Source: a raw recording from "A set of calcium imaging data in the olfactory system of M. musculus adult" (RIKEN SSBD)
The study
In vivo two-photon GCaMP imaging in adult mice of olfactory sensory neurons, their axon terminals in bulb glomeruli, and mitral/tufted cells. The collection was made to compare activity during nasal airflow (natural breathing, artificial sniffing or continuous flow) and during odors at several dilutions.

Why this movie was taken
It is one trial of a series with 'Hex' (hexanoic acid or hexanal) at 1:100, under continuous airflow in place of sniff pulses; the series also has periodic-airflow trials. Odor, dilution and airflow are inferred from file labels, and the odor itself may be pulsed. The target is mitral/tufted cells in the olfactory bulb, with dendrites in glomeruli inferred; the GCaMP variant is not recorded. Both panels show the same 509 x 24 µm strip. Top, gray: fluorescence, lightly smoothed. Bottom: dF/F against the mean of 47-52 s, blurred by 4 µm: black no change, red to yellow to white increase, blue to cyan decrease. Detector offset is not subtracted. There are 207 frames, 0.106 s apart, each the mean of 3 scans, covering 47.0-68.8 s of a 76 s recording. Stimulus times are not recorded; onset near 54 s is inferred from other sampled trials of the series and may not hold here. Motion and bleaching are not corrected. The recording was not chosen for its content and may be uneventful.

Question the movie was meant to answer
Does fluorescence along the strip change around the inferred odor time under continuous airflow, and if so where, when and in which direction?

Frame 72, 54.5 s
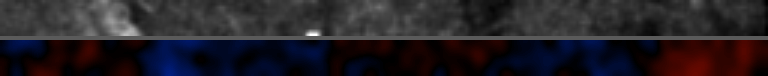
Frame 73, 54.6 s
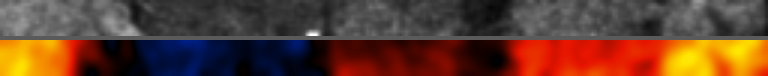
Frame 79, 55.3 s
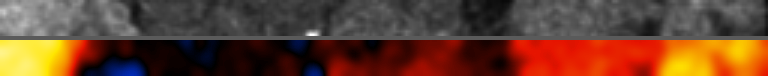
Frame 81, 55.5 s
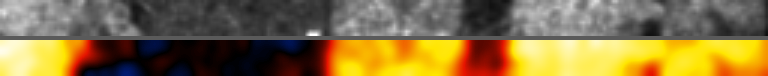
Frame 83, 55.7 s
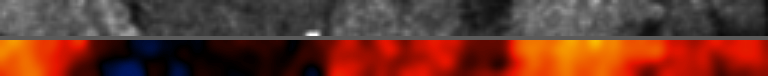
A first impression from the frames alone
Mitral/tufted tufts burst ten times at about 0.60 s intervals under nominally continuous airflow, with a fixed order between glomeruli. Seen: the kymograph at the far-end border shows ten evenly spaced bursts that begin and end with the response. Both ends lead and the groups flanking the gap follow about 0.1 s later, again in the second burst. Established: these cells can follow pulsed odor. Inference: the odor is probably delivered in 0.6 s pulses even though the carrier flow is steady, or a flow-control ripple modulates it. This matters because a trial labelled continuous is then not temporally unstructured, and the study's comparison with sniffing depends on that.

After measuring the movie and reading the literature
Smell neurons follow ten odor pulses in order
In a steady stream of air, the mouse smell-relay regions that responded strongly flashed ten times, once every 0.6 seconds and in the same order each time, most likely because the odor itself was delivered in pulses.

What cannot be tested comes first: no odor, pressure or breathing trace exists, so the cause of the rhythm is inferred.

Mitral and tufted cells carry smell information out of the olfactory bulb, and their dendrites are probably what fills the regions seen here. The first reader saw ten bursts in a fixed order under nominally steady airflow. Both are real. Six of six clearly responsive regions show ten peaks between 54.7 and 60.3 s, at 1.66 Hz. The two stretches beside the dark gap follow both ends in 10 of 10 bursts here and in 40 of 40 across four movies, by peak time and by half-rise. The delay is about 0.1 s. The two ends should be called tied: the small lead of the far end holds in only 6 to 9 of 10 bursts by half-rise. A further region beside the bright patch, missed by the reader, pulses weakly and lags by about 280 ms with more scatter.

Pulsed odor explains this best. The train occurs only with the response, has the sister trials' sniff period, and moves with odor onset: onset shifts by 115-125 ms and phase by 123-132 ms between the two steady-flow trials, in 5 of 5 regions. That is one trial pair, and a bulb rhythm triggered at onset would pass the same test; its match to the sniff period would then be a coincidence. Against the reading, two regions in the other steady trial show a 1.67 Hz amplitude ranking high after odor, though only 0.03-0.04 dF/F. A small flow ripple also cannot be excluded.

Averaging does not create the order: three more frames of averaging change lags by 8 ms or less. The order is not monotonic along the strip, so scanning does not explain it. Spatial smoothing can blend borders, which may affect the narrow 'cell' region.

The finding does not harm the study. Pulsing odor in steady air keeps odor rhythm while removing airflow rhythm. The likely source is Iwata and colleagues 2017, not read, summarized elsewhere as showing that odor phase shifts are lost without mechanical stimuli. The nearest paper opened already shows mouse mitral and tufted cells following odor pulses.

One lead remains. The order resembles that under airflow alone (r 0.94-0.95 over five regions), but agreement falls to 0.81-0.89 when the late region is included. With one strip and one odor, no general claim follows. Overall: sound, repeatable and ordinary.

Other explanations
Breathing sampling a steady odor (3%): against it, the period matches the sniff machine, the train is ten cycles long, and phase moves with onset (one trial pair). For it, nothing measured; breathing was not recorded.

Intrinsic bulb rhythm started by a steady odor (2%): would also reset at onset, so the phase test does not exclude it. Against it, the period equals the artificial sniff period.

Flow or pressure ripple tied to odor delivery (2% as sole cause): airflow alone drives the long stretch and bright patch before odor in periodic trials (about 0.28 and 0.19), while in continuous trials both are flat before odor and the bright patch stays near 0.03 during it. The long stretch's lag also differs: 265-286 ms here against 87-91 ms for airflow alone. It does pulse weakly (0.10-0.12) in continuous trials, so a minor ripple is not excluded.

Scan order, motion, bleaching: order is not monotonic along the strip and breaks at region borders.

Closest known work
Nearest opened: PMC9145232 (passages). Same: mouse mitral/tufted cells follow odor pulses (2-20 Hz), with air-only controls. Differs: single-cell electrophysiology; no glomerular lag map under steady versus rhythmic nasal flow.

Iwata 2017 (no PMC id; not opened; known through passages opened in PMC12506969, a check, and PMC7378796): probably the source, same phase measure.

PMC3027679 (passages opened): continuous odor-free nasal flow gives no slow LFP rhythm in rats, matching the quiet baseline here. Differs: no pulsed odor.

PMC6597857 (passages opened; opening): two-photon imaging of mitral/tufted dynamics with artificial inhalation. Differs: odor comes with inhalation.

PMC8059884 (not opened; search opening only): inhalation-linked input to mitral/tufted dendrites varies in onset latency, so differing glomerular delays are ordinary.

Left as new: only these lag values in this strip.

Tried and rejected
Order as noise or a product of sinusoid fitting: rejected (40 of 40 bursts by two fit-free methods). Temporal averaging: averaging the traces over three further frames changes lags by at most 8 ms, so averaging does not create them. Narrowed: R leading L (6-9 of 10 by half-rise). Narrowed: same order under airflow alone (see novel case). Corrected: the half-rise of R in trial 38 first caught the second burst (55.213 s); recomputed as 54.573 s. glo2 and glo3 are tied in continuous flow but separate by 12-19 ms with periodic flow. The worry that the trials are mislabelled or undermine the study is not supported, since pulsed odor in steady air would be the natural control; this is inferred.

